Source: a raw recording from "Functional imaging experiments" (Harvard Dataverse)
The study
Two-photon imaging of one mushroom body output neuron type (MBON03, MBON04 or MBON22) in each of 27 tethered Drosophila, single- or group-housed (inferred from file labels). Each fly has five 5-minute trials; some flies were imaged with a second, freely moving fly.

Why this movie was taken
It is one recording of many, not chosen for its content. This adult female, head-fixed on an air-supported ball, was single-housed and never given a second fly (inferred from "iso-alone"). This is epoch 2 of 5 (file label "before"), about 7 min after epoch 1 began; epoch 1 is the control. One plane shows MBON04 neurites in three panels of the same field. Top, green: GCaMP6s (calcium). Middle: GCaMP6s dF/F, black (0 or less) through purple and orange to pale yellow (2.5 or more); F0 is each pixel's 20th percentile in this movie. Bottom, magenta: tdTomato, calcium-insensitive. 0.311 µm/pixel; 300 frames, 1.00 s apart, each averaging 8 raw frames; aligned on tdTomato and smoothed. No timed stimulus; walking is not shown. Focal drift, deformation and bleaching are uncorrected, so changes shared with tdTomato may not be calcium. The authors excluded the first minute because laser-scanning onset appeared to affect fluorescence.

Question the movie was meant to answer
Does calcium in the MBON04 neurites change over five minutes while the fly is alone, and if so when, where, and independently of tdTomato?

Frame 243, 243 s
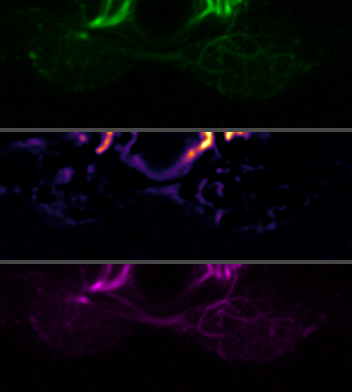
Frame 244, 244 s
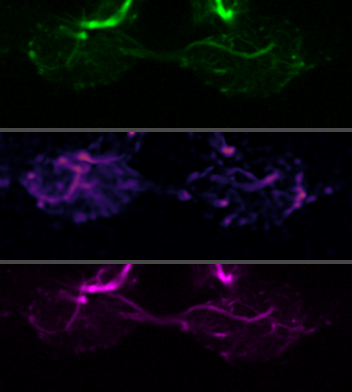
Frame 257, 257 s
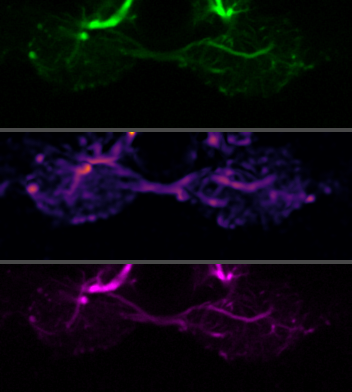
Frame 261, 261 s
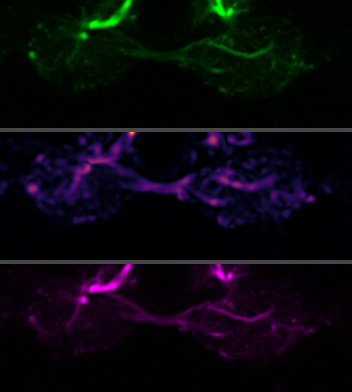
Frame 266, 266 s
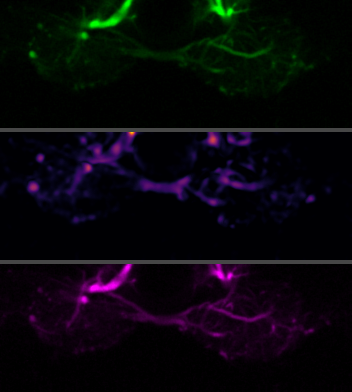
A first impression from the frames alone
MBON04 leaves its low-calcium state within about a second of the end of the brain's large rhythmic swings. Frames: in the kymograph the alternating pattern runs to about 243 s, then stops abruptly, and diffuse twig signal appears at 244 s and persists. According to the notes, twig GCaMP relative to tdTomato is about 25-45% above position-matched quiet moments at 244 s and about 50% above at its peak. It stays nearly flat through the long swinging period. Established: the group of cells that includes MBON04 suppresses sleep when activated, and rhythmic visceral or proboscis movements can accompany rest in insects. Inference: the fly may have switched from a quiescent state to an aroused one, with body pump and MBON04 output changing together. Either could lead, or a third factor such as walking onset could drive both. This is one clear transition, supported by the inverse relation reported for the other epochs.

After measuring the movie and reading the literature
Neuron brightens when slow brain swings stop
In one recording of one fly, the brain's slow rocking (about every 13 seconds) stopped after an unusual jolt and, within one to three seconds, calcium rose by about 35-40% in the fine branches of one neuron type; in the same fly's other recordings the two changes are only loosely linked.

What cannot be settled comes first: walking, proboscis and abdomen are unseen, all five recordings are of one animal, and there is no calcium-insensitive green control. The event is real; its cause is untested.

MBON04 belongs to a glutamatergic group of mushroom body output neurons whose activation suppresses sleep. Here the brain rocks between two positions about every 13 s for over three minutes, while the GCaMP/tdTomato ratio of the fine neurites varies by only about 3%. Rocking alone therefore does not produce a large ratio change.

At frames 242-243 the brain makes an unusual excursion. At 244 the tissue is back in a familiar plane, its tdTomato image correlating at 0.985-0.989 with earlier frames, yet GCaMP is 40% higher in the left arbor and 15% higher in the right, with tdTomato unchanged. The right catches up in two seconds. Rocking falls to about a third until at least 292 s. The ratio sags, rises again at 257 and stays raised to the end. Averaging eight raw frames could blur the order of events within a second but could not create a rise in green alone.

Is rocking generally linked with calcium in this fly? The sign is inverse in five of five epochs, and beyond chance in three of the four others. Of 21 testable calcium rises, 16 go with reduced rocking (circular-shift p<0.001); without this epoch 14 of 19 (p 0.0016), and without epochs 2 and 3 only 9 of 14 (p 0.044). Ten of 23 rises follow an unusual displacement within two frames, against about four expected (p 0.003).

But the link is loose. Of 14 drops in rocking, five bring a sustained rise of at least 10% and three bring a fall; in epoch 4, the rocking's largest drop (frame 139) accompanies a 9% fall in ratio. Transition-level correlations are near zero in epochs 4 and 5 (r -0.14, -0.11). Only one other clear sharp case exists, epoch 3 frame 120, and it has no jolt. Left-first onset is not a rule (8 left, 3 right, 12 tied). Epoch 2's high correlation rests mostly on this single event.

The likeliest account is that the fly moved or became more active, interrupting an internal pump while MBON04 calcium rose. Walking brings brain-wide activation, and sleeping tethered flies show rhythmic proboscis movements, but sleep, arousal and the pump are inference. A passing stimulus, or coincidence, remains credible. MBON04 leading is unlikely, because displacement came first.

I could not find the source paper; no passage read links brain displacement to MBON calcium. Aligning the archived treadmill estimates to this event and to epoch 3 frame 120 is the deciding test.

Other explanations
1) A brief sensory or self-generated event at 242-243 (air, ball, grooming, proboscis) excited MBON04 and separately interrupted the pump, with no lasting state change. About 27%. For: jolt first; ratio sags within about 10 s. Against: ratio stays raised and swings small for nearly a minute.
2) Coincidence of two slowly varying signals. About 18%. For: weak link at transitions in E4/E5; E4 139 counter-case. Against: inverse sign in 5 of 5 epochs; circular-shift result survives leaving out E2.
3) Optical or processing artefact. About 4%. For: focus changes greatly, and the later matches are poorer (r 0.97-0.98). Against: tdTomato flat, frame 244 plane-matched, full swings move the ratio only about 3%, background falls.
4) MBON04 stops the pump. About 1%: displacement precedes calcium at 1 s resolution.
Scan-onset brightening is separate (first 30 s, all epochs); E3 has high ratio with large displacement then.

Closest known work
Nearest: PMC4273436 (opened): activating drivers that include MBON-beta'2mp_bilateral suppresses sleep. Same cell group; activation rather than recording; drivers cover several cell types; no brain movement.
PMC10168698 (opened): brain-wide calcium rise at walking onset; no MBON04 result or brain pulsation in the passages read.
PMC4637407 (opened): this wake-promoting MBON group responds to stimulated PAM dopamine neurons; evoked, not spontaneous.
PMC10881036 (opened): rhythmic proboscis and antennal movements in sleeping tethered flies; no MBON.
PMC2944847 (opened): mosquito heart direction alternates every 2-4 s; one possible kind of pump, but another insect and faster.
PMC8623483 (opened): no passage on heart reversal.
Left as new: a spontaneous MBON04 rise at the interruption of a slow two-state brain displacement, and a loose inverse relation between them, in one fly.

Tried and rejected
Focus or position as the cause of the rise: rejected by tdTomato nearest-neighbour matching; position predicts the ratio poorly (cross-validated R2 -0.22 to 0.32). Green leak: rejected. Bleaching: wrong sign.
Strict coupling (rise if and only if swings stop): rejected. Jolt as a necessary trigger: rejected, 13 of 23 without.
Left-first onset as a rule: not established; left earlier in 8 rises, right earlier in 3, tied in 12.
E2's own r of about -0.9 rests largely on this transition; in 60-235 s blocks r is -0.47, n=11, ratio range only 0.96-1.02.
tdTomato brightness also falls with amplitude (r -0.18 to -0.60), so only ratios are used. My earlier random-time p value treated overlapping windows as independent and is replaced by the circular-shift test in a check. Adult-fly heart-reversal papers: none found.
Processing: each frame averages 8 raw frames, aligned and smoothed. Averaging mixed positions affects both channels, so it cannot make a green-only rise, but order within about a second is unresolved. dF/F was not used. Display black point is unknown, so percentages are approximate; the mask omits the brightest 5% of pixels. This epoch was picked for its contrast, so its size is probably above typical.

